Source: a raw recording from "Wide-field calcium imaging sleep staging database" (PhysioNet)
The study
A collection of GCaMP recordings from 12 mice at 16.81 Hz, with each 10 s epoch scored by the authors as wake, NREM sleep, REM sleep or artefact.

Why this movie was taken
It is one recording of many in a sleep-staging collection. This minute of mouse Ms7 was picked to hold a change of state if there was one, not for what the images show, so it may be uneventful. The authors' scores are REM sleep for 0-30 s and awake for 30-60 s; no stimulus is stated. The view is live widefield imaging of the whole dorsal cortex, in one panel, front apparently up. Grey level reports GCaMP signal as processed by the authors: mid-grey is baseline, white +4.9%, black -4.9%, with one contrast throughout; outside the brain is black. The 504 frames cover 0 to 60 s (about 0.12 s each), each the mean of 2, enlarged 4-fold; about 252 are distinct in the file. Scale is not recorded. Single cells are not resolved. The whole-brain mean appears to have been removed, so shared slow waves are hidden and regions can look opposed. Exact genotype is not given.

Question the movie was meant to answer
How, if at all, does the spatial pattern and timing of cortical calcium signal differ between epochs scored as different states?

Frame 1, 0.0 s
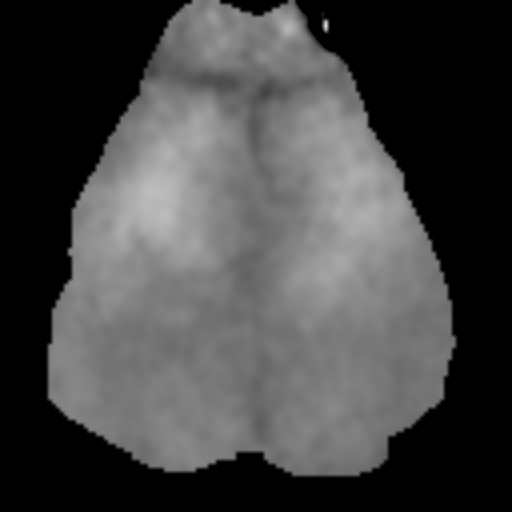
The dorsal cortex of mouse Ms7 lies in view as two hemispheres, with frontal and motor areas toward the nose, somatosensory areas at the sides, and visual and retrosplenial areas at the back. The dark seam across the front probably marks the rostral rhinal veins, which follow the border between frontal lobe and olfactory bulbs and join the superior sagittal sinus there (PMC4466257), so the tissue ahead of it is probably olfactory bulb. GCaMP brightens when calcium enters active neurons, so each patch sums the cell bodies, dendrites and axons of very many cells. Thalamic input, callosal links between hemispheres and brainstem and forebrain modulators shape these patterns. In REM sleep, other work shows high cholinergic tone with little noradrenaline or serotonin, an activated cortex and slack muscles; waking restores the monoamines and sensory and motor traffic. The recording asks whether that switch, scored at 30 s, reorganises cortical activity.

Now, in scored REM, the cortex is modestly patterned: lateral frontoparietal cortex, probably somatosensory with some adjacent motor cortex, sits about 1.5% above baseline in both hemispheres, slightly more in the left, while midline and much of posterior cortex lie near or slightly below it. The rough mirror symmetry fits callosal or shared thalamic drive. With the brain mean removed, the dimmer areas need not be silent, and the dark midline and frontal seams probably reflect blood absorbing light rather than inactive neurons. One frame cannot identify REM.

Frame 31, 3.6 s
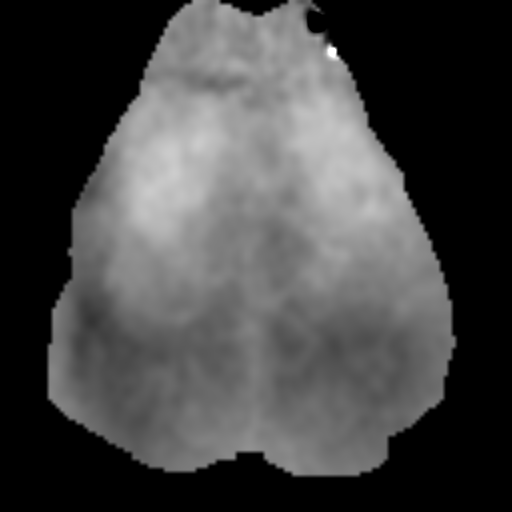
Within scored REM, the cortex is separating into two opposed territories: frontal-motor and anterior somatosensory areas gain activity relative to the brain mean while lateral visual and neighbouring parietal areas lose it. The posterior GCaMP decline begins by about 1.2-1.8 s, clearest at first in left lateral visual cortex, and becomes strong on both sides by 3.6 s; the right anterior patch catches up with the left, both reaching about 2% above the mean. Cortex along the posterior midline, probably retrosplenial, stays near baseline, so the decline spares part of the back.

This build-up over seconds, in place and in both hemispheres, suggests a slow shift in shared thalamic or neuromodulatory drive rather than a travelling wave. Mean removal could exaggerate the opposition, and residual blood-volume change could contribute. Other work links REM to raised occipital and retrosplenial activity with low sensorimotor activity (PMC9653484), so this moment is closer to the reverse of the usual REM pattern.

The dark seams fade and return within about 0.6 s, so fluctuating blood or slight brain movement must add to any fixed vessel absorption.

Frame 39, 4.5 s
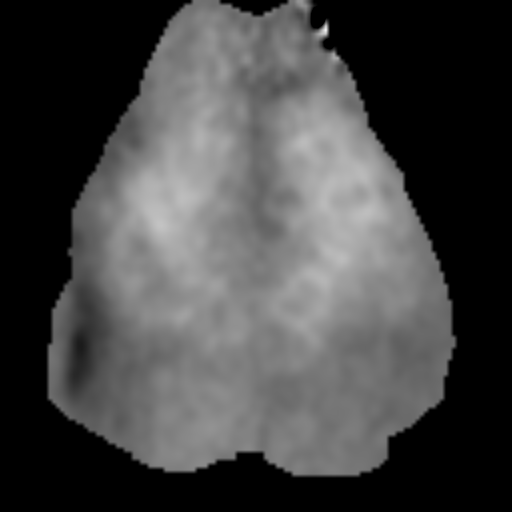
The opposition between front and back is now relaxing, still within scored REM. Visual and neighbouring parietal cortex recover toward the brain mean in both hemispheres over about 0.9 s, faster than they declined, while the left frontoparietal patch loses its lead. Medial parietal cortex, just behind the anterior patches, rises to slightly above baseline by 4.4-4.5 s, so the boundary between the territories softens and moves back. A fading shared drive, with parietal areas newly recruited, would explain this; with the mean removed, a fall in front could by itself lift the back.

The far lateral edge of left posterior cortex does the reverse, darkening steadily into a narrow strip with no right-hand partner. Callosal or shared thalamic drive would normally engage both sides, so local blood or slight brain movement is more likely than silenced temporal cortex. The anterior midline seam also returns by 4.4-4.5 s, probably for similar reasons. The scored state has not changed, so this pattern varies within REM.

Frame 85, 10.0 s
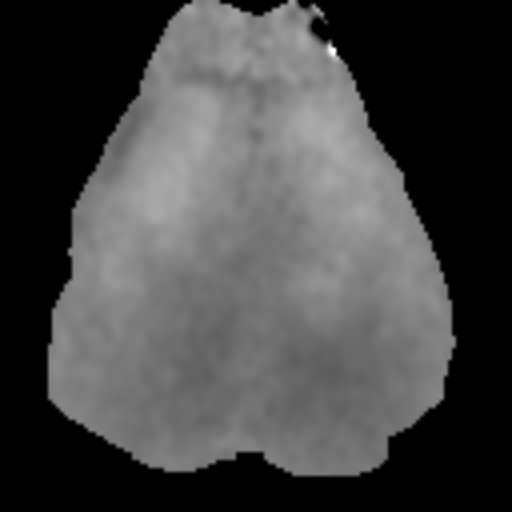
The frontal-motor and anterior somatosensory territory stays engaged in both hemispheres, at least 1% above the mean, until it weakens between 9.1 and 10.0 s, while the low-activity zone moves within posterior cortex. At 3.6 s lateral visual cortex was lowest. By 9.1-10.0 s lateral areas are near baseline and the decline lies medially, in parietal, medial visual and probably retrosplenial cortex on both sides. Near-symmetry fits shared thalamic or callosal coupling, and the changed territory suggests that different posterior networks disengage in turn within scored REM. A relative rise elsewhere could also lower these areas after mean removal.

The relaxation seen at 4.5 s proves partial: lateral visual cortex keeps recovering until about 8 s, but the anterior territory never disengages. The right parietal gain peaks near 5 s, lapses by about 6.2 s and reappears at 7.3-8.2 s. Both peaks come as the midline and frontal seams darken, so blood or slight movement may contribute to them.

The left lateral strip fades over about 3 s without spreading, while a second dark spot appears further forward on the same margin. Both favour local blood or movement at the edge over a cortical event.

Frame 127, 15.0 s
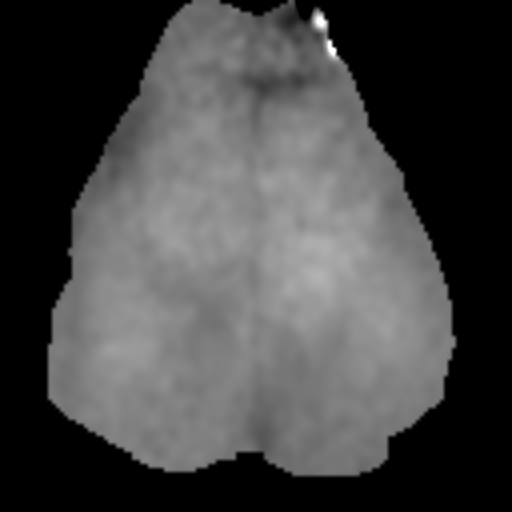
The front-back opposition largely dissolves, and activity relative to the brain mean shifts into parietal and posterior somatosensory cortex, still within scored REM. The lateral frontal-motor and anterior somatosensory patches fade over about 1.3 s, leaving the cortex nearly even at 11.2-11.4 s; a weak frontoparietal gain with a medial visual dip returns briefly near 11.9 s. A right parietal focus, faint at 10.9 s, strengthens by 12.5 s and is broad at 15.0 s, with a weaker left counterpart lying further forward. This uneven partnership suggests local recurrent or thalamic drive added to a shared bilateral input, though that is a guess.

Medial visual and neighbouring parietal cortex recover by 13.4 s, dip on both sides at 14.2 s and partly recover by 15.0 s, while lateral visual cortex rises slightly on both sides, more on the left. Such sub-second changes show that posterior activity fluctuates without a change of scored state.

The right parietal gain is clear at 12.5 s, before the frontal seam darkens again near 13 s, so it does not need that event. Over most of these seconds, however, parietal signal rises as the seam falls, so blood or movement may still contribute.

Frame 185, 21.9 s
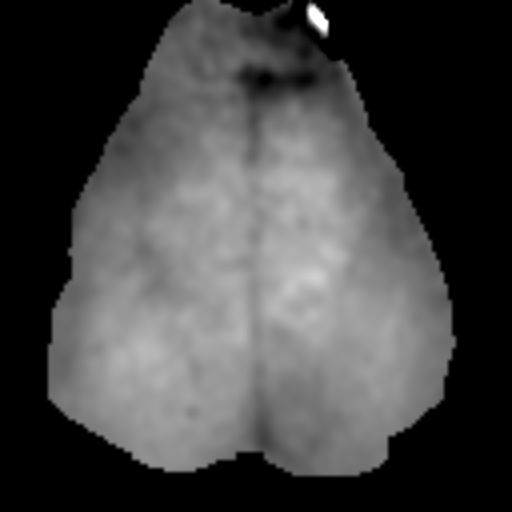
Within scored REM, medial visual and probably retrosplenial cortex disengage again: both sides dip by 16.2 s, the right more deeply and lastingly, and both are lowest at 20.2-20.8 s, so the recovery at 15.0 s was brief. The right parietal focus holds at just over 1% above the mean until about 19 s and then halves by 20.8 s. Fine dark branches run out from the midline into both hemispheres at 17.5-18.7 s, probably veins draining to the sagittal sinus. A small bright spot beside the midline from about 18 to 21 s sits where the right branch meets the sinus, so it is more likely vascular than a focus in medial motor cortex.

Between 20.8 and 21.9 s the pattern changes abruptly. Medial frontoparietal and left visual cortex rise, the posterior dip largely lifts on the left but persists on the right, and both lateral margins fall. The midline and frontal seams darken sharply together, and fine vessel-like texture appears in right parietal cortex. This points to a surge in blood volume or slight brain movement, perhaps with a REM twitch or brief arousal, mixed with any neuronal gain. With the mean removed, the dark borders could also lift the centre, so this is not evidence of waking.

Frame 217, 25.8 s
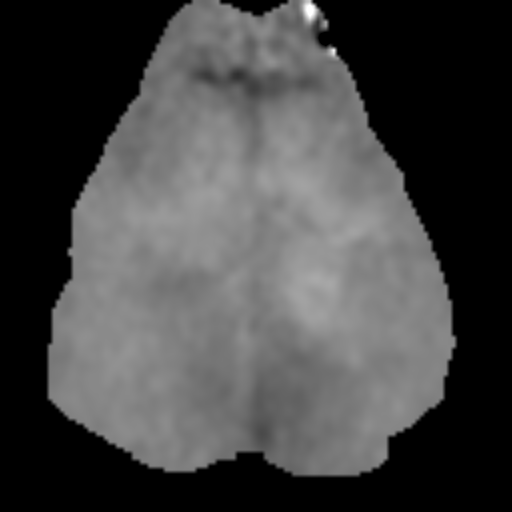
The abrupt disturbance peaks at about 22.5 s and then subsides over roughly three seconds, returning the cortex to the modest regional pattern of scored REM. The frontal and midline seams fade while medial frontoparietal and left visual cortex fall back and the lateral margins recover. This shared time course, with a fast onset and slower decay, fits a transient blood-volume change, probably with slight brain movement, and mean removal could have exaggerated the central gain. A brief burst of neuronal activity that dilated vessels remains possible. Fine curved lines in right frontoparietal cortex at 24-25 s, probably vessels, support a vascular part.

By 25.8 s right parietal cortex is still modestly raised and right medial visual and probably retrosplenial cortex still low, while the left medial posterior dip has returned more weakly. This resembles the arrangement before the disturbance, so the underlying cortical pattern probably persisted through it, with no sign of a lasting switch to waking.

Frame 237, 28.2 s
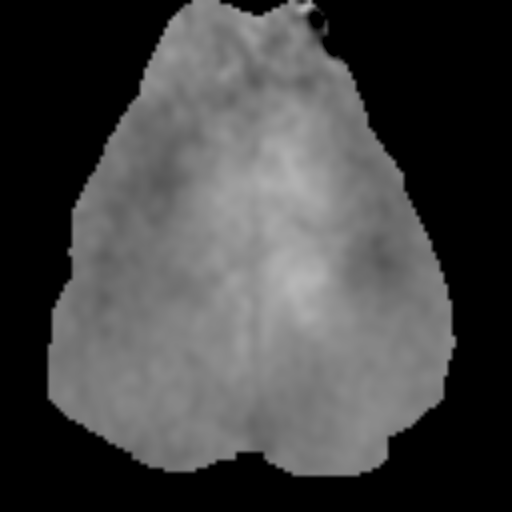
Activity relative to the brain mean is reorganising from a front-back into a medial-lateral arrangement, in the last seconds of scored REM. Medial motor and neighbouring parietal cortex gain from about 27.0 s, more strongly on the right, where the parietal focus weakens at 26.6-27.3 s and then recovers. Lateral cortex, probably somatosensory, falls on both sides: the right dip holds its place from 27.3 s, while the left one shifts forward from posterior somatosensory toward anterior lateral cortex by 28.2 s. The right medial visual and retrosplenial dip largely lifts.

The frontal seam fades by 27.0 s as the medial gain builds, so this change looks less vascular than the surge at 21.9 s. A shift in shared thalamic or neuromodulatory drive, with unequal local responses, is my guess, though mean removal couples medial gain to lateral loss. The pattern that outlasted the disturbance is now largely gone, but ten-second scoring cannot show whether arousal has begun.

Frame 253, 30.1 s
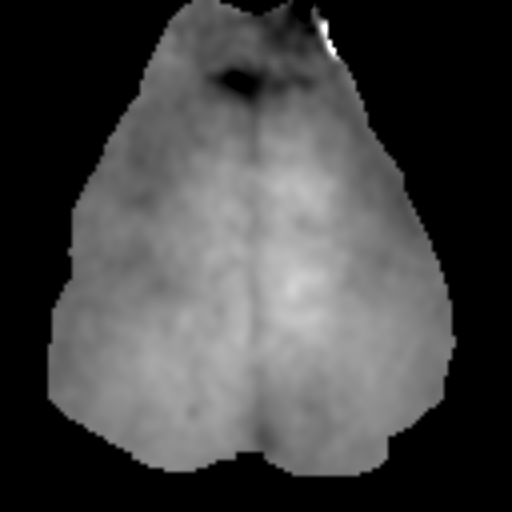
The medial-lateral arrangement persists through the scored REM-wake boundary, while a strong blood- or movement-related disturbance builds over it. Medial motor and parietal cortex, especially on the right, gain further from 29.0 s. The focal lateral somatosensory dips soften on both sides, and left visual cortex rises by 29.7-30.1 s while right medial visual and probably retrosplenial cortex stay near the mean. A focal loss in right frontal-motor cortex at 28.6 s comes and goes within about 0.1 s, too fast for GCaMP to report neurons falling silent and recovering, so movement is likelier.

Where the rostral rhinal veins meet the sagittal sinus, the signal begins falling at 28.7 s, first just left of the midline, reaches the display floor by 29.3 s and spreads along the midline. Such a loss is too vessel-like for neuronal silencing. Because the medial gain started near 27.0 s, the disturbance cannot explain its onset, but mean removal may inflate its later growth.

Arousal with body movement is my guess. In other work, waking from REM constricts arterioles and lowers cortical blood volume within seconds (PMC7758068), so simple dilation fits poorly. The similar surge at 21.9 s, within scored REM, means this pattern alone does not identify waking.

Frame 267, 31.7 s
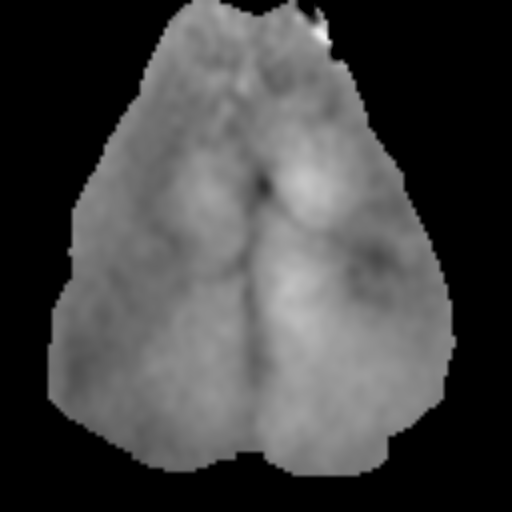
In the first seconds scored as wake, medial motor and parietal cortex stay engaged, more strongly on the right, while the blood- or movement-related disturbance changes place. The right parietal focus is strongest at about 30.5-31.1 s and then weakens, but the right medial motor patch holds, with a fainter left partner. Right medial visual and probably retrosplenial cortex rise from the mean to about 0.6% above it by 30.7-31.5 s, as left visual cortex loses its gain and its lateral margin falls. Lateral somatosensory cortex starts to fall on both sides from about 31.3 s, most focally on the right.

The loss along the rostral rhinal veins shifts rightward, then clears abruptly between 31.1 and 31.5 s. A spot beside the midline darkens instead, with a curved branch crossing the right hemisphere and a shorter one on the left; the same branches recur in other recordings of this mouse, so they are veins draining to the sagittal sinus. Such a quick switch suggests brain movement or redistributed blood, perhaps as the mouse moves on waking. The right branch runs toward the somatosensory dip and edges the motor patch, so both may be partly vascular.

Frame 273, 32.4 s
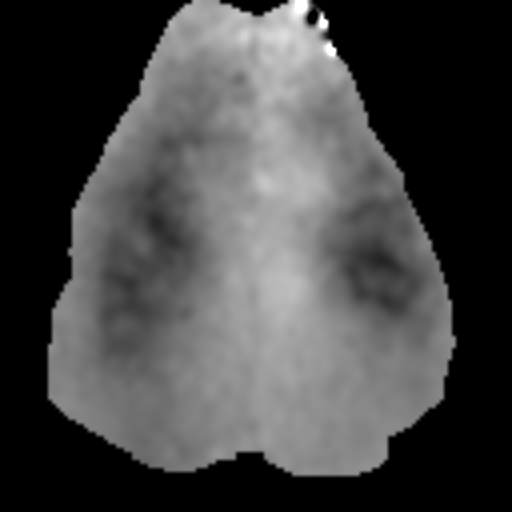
In early scored wake, lateral cortex, probably somatosensory, disengages on both sides relative to the brain mean. The two dips deepen together, reaching about 2.4% below the mean on the right and 2.0% on the left by 32.4 s; the right stays compact, while the left is a longer band reaching further forward, as its posterior lateral margin recovers. This near-mirrored change suggests a shared thalamic or neuromodulatory shift. Medial cortex loses its separate motor patches as the right one weakens and the left fades, leaving a broad, modest gain along the midline. The olfactory bulb region also brightens, more on the right, perhaps with sniffing, movement or less blood. Mean removal may create part of the midline gain, and could turn a weaker-than-average lateral rise into an apparent fall.

The midline venous spot and its branches fade by about 32.2 s as the dips deepen.

Correction: the right dip therefore does not depend on that branch, as suggested at 31.7 s. Its ring-like texture and the left band's mottling still allow local vessels to contribute. Dilation is not a safe explanation: in other work whisking widens somatosensory arterioles only slightly, whereas waking from REM constricts them (PMC7758068).

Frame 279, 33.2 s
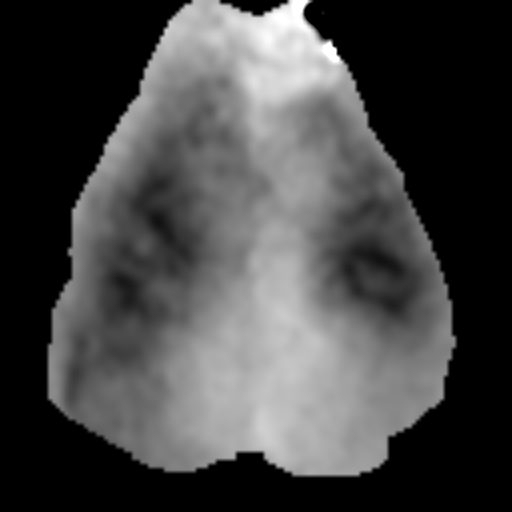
Lateral somatosensory cortex keeps disengaging on both sides in early scored wake, reaching about 3.2% below the mean on the right and 2.6% on the left near 33.0 s, while activity relative to the brain mean shifts backward along the midline. The dips deepen largely in place, the left spreading toward frontal-motor cortex, whereas medial visual and probably retrosplenial cortex rise on both sides from about 32.6 s. Smooth, bilateral change over half a second suggests a shared arousal-related drive, perhaps with visual input on waking. However, mean removal could create the posterior gain from lateral loss, and the dips' persistent ring and mottling favour some vascular share.

A thin oblique vein crosses the midline toward the right dip at 32.6 s, nearly vanishes, and returns at 33.0 s, too briefly for a cortical state change. Slight movement, perhaps linked to breathing, is likelier. The left posterior lateral strip also reappears without a partner.

The right olfactory bulb region climbs to nearly 4% above the mean, behind a sharp border along the rostral rhinal veins. Sniffing on waking could drive it, but the region has just lost a deep venous shadow, so movement or departing blood is likelier.

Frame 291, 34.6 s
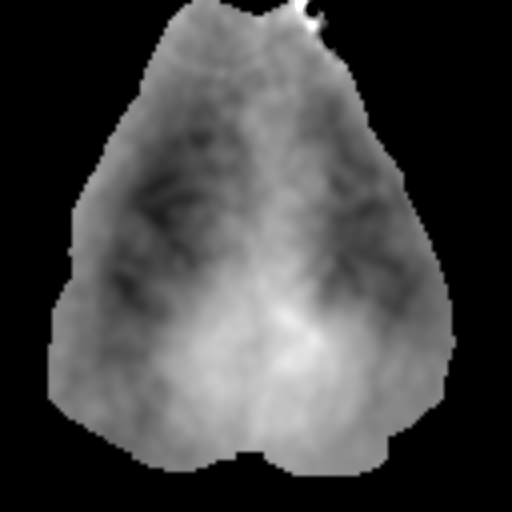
Posterior medial cortex, probably medial visual, retrosplenial and neighbouring parietal areas, engages further on both sides in early scored wake. From about 33.6 s a focus at the right parietal-visual border brightens and then holds its place to 34.6 s, at over 3% above the mean, with a broader, weaker left counterpart. Shared arousal-related or visual thalamic drive with a stronger local response on the right is my guess, though the focus has a narrow angled ridge that could follow a vessel edge. This medial gain with sensorimotor loss is what other work reports in REM and drowsiness rather than active wake (PMC9653484), so it does not by itself indicate alertness.

Lateral somatosensory cortex stays low, but the right dip softens and its ring opens into branching lines, while curved streaks sharpen on the left. This vessel-like texture strengthens the case that surface vessels supply part of the dips.

The olfactory bulb gain fades from about 33.6 s and is nearly gone by 34.6 s, the midline vein darkens only briefly at 33.4 s, and the left lateral strip peaks near 33.6-33.9 s, then clears. The posterior gain outlasts all three.

Correction: because the posterior gain grows while the right dip softens, lateral loss alone explains it less well than suggested at 33.2 s, although the fall in the bulb region could still contribute through mean removal.

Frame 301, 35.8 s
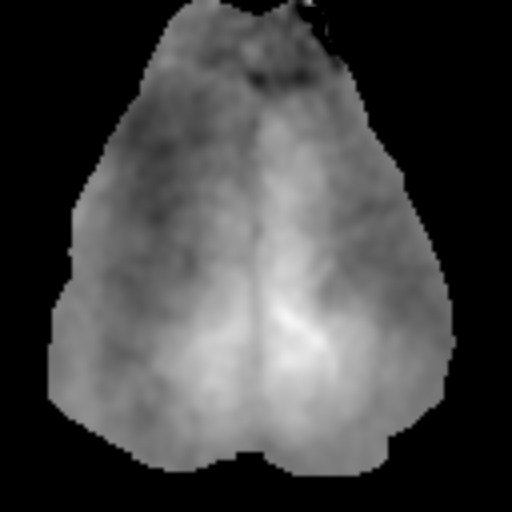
Lateral somatosensory cortex is re-engaging, or shedding a blood-related loss, on both sides in scored wake, while posterior medial cortex stays engaged. The right dip fades first, by about 35.4 s. The left recovers more slowly and unevenly, leaving a smoother low band in anterior lateral cortex by 35.8 s. Its streaks and small dark spots fade along with the depth of the dip, which suggests that a vascular share is receding, though neuronal recovery could run alongside.

The posterior gain narrows slightly toward the midline, mainly on the left, as medial motor and parietal cortex rise again on the right. That right strip ends sharply at the midline vein, which darkens from 35.4 s, so sideways brain movement or blood may exaggerate it. The frontal seam darkens, clears at 35.2 s, then returns more strongly on the right, too fast for a state change; body movement is my guess. The right parietal-visual ridge stays fixed and sharp, favouring a vessel edge within a broader, probably neuronal gain.

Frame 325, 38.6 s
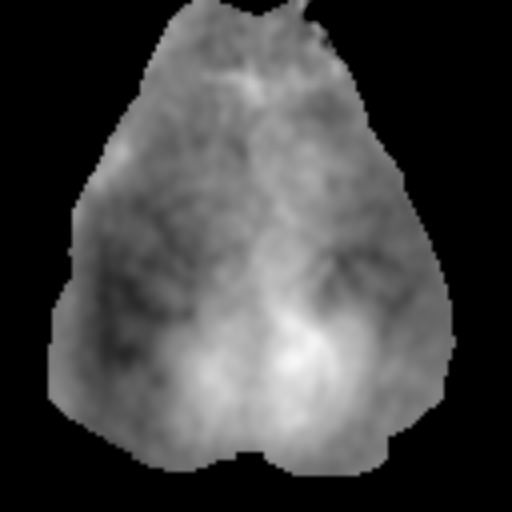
Posterior medial cortex stays engaged in scored wake, while lateral somatosensory cortex falls again on both sides. The visual-retrosplenial gain becomes rounder and stronger on the right by 38.2-38.6 s, reaching about 4%, with a more distinct left focus. Its sharp ridge softens as the gain persists, so a vessel edge cannot explain most of it. Sustained arousal-related or visual thalamic drive is my guess, though mean removal still ties it to the lateral loss.

On the left, the low zone shifts backward: anterior lateral cortex is lowest at 36.3-37.2 s and recovers by 38.6 s, while posterior somatosensory cortex, probably including barrel cortex, deepens from about 37.3 s. The two overlap, so this looks like exchange between places rather than a travelling wave. In other work facial movements raise somatosensory and motor calcium in wake (PMC9653484), so whisking alone would not be expected to produce this loss. The right dip regains its branching lines from 36.7-37.2 s, suggesting a renewed vascular share.

The right medial motor strip fades as the midline vein clears. The frontal seam reverses from dark to bright within 0.5 s, fitting movement.

Correction: the somatosensory recovery at 35.8 s was only a lull.

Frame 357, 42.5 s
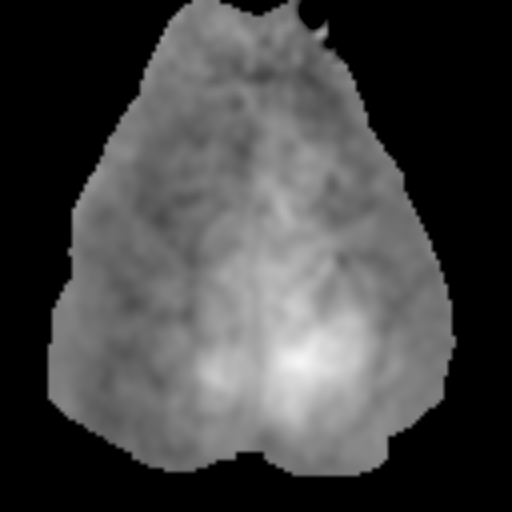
Left posterior somatosensory cortex, probably including barrel cortex, partly recovers toward the brain mean in scored wake, while right posterior medial cortex stays engaged. The left dip halves by 41.2 s to a mottled band and then levels off about 1% below the mean; the right dip shrinks to a small spot with faint branches, probably a vessel. A receding vascular share would fit this pace, though returning sensory activity could run alongside.

The left visual-retrosplenial gain narrows to a small focus from about 40.0 s as the left dip lifts, so mean removal may have inflated it. The stronger right gain persists to 42.5 s at about 3%, favouring sustained local activity, perhaps visual thalamic drive during waking, as a guess.

Left frontal-motor cortex remains about 0.5% lower than the right, as both sink slightly near 40 s and recover. The frontal seam darkens on the left at 40-40.7 s, clears by 41.9 s and returns further right. A thin oblique line beside the midline in right medial motor cortex brightens gradually and stays fixed; it follows a vein that darkened at 31.7 s, so it is a vessel, probably holding less blood or slightly displaced.

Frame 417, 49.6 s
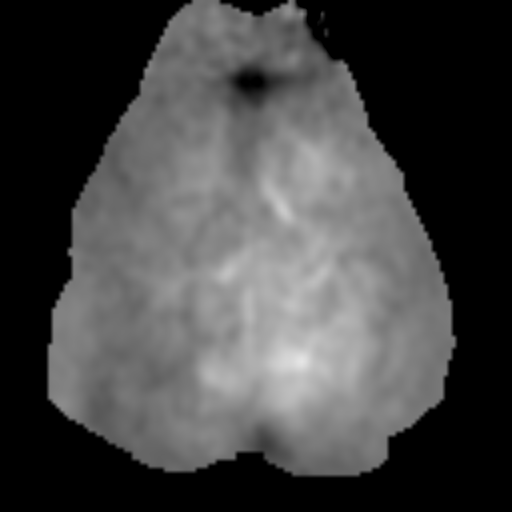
In scored wake, posterior medial cortex partly disengages. The right visual-retrosplenial gain stays near 3.3% until about 46.0 s, drops over some two seconds and then levels off near 2.4%, with a brighter core near the midline and a weaker left partner. Parietal cortex gains on both sides from about 44.5 to 46.5 s, to 2% on the right, and then eases. Lateral somatosensory cortex is near baseline on the right and still slightly low on the left, and medial motor cortex is modestly raised, mainly on the right. Arousal-related or visual thalamic drive settling to a lower level is my guess, though mean removal ties the posterior fall to recovery elsewhere. Left anterior lateral cortex is low at 44-46 s and recovers by about 47 s.

The line in right medial motor cortex sharpens by 43.7 s and persists, and similar bright lines appear in left parietal cortex and along the posterior midline by 47.2-48.4 s. They follow veins, which probably hold less blood or are slightly displaced, and are not active neurons. The loss along the rostral rhinal veins peaks at 44.9 s, nearly clears at 47.2 s and returns to the display floor at 49.6 s. The parietal gain follows this loss at 44.5-46.5 s, so movement or blood probably supplies part of it; the posterior decline matches it less well.

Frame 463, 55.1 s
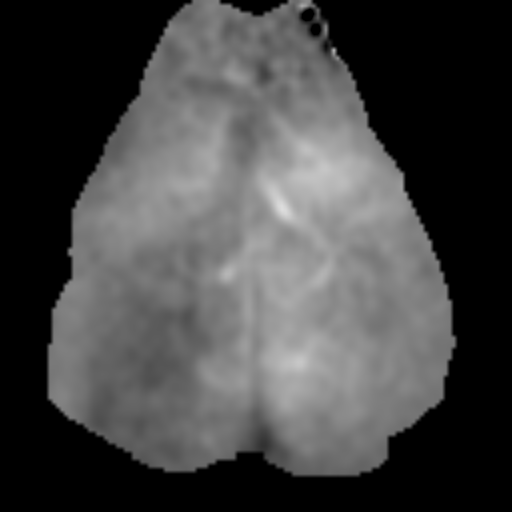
In scored wake, activity relative to the brain mean shifts from right posterior medial cortex toward frontal-motor and anterior somatosensory cortex. The right visual-retrosplenial gain first rebounds, joining raised parietal and medial motor areas at 50.6-51.4 s, then weakens to a small core by 55.1 s. Left parietal and lateral visual cortex sink from about 53 s, with only a faint right counterpart, and both anterior territories rise from 53.9 to 55.1 s, more on the right. Redistributed thalamic or arousal-related drive is my guess, though mean removal links these changes. The anterior part of this pattern recalls early REM, so it does not separate the two states here, but right visual-retrosplenial cortex is still about 1.3% above the mean, whereas it lay about as far below it at 3.6 s.

The rebound coincides with the deepest loss along the rostral rhinal veins and stops sharply at the midline, so movement or blood may inflate it. That loss has cleared by 51.8 s and recurs only briefly near 54.2 s, so it does not account for the anterior gain. The bright oblique lines stay fixed throughout, as expected of vessels.

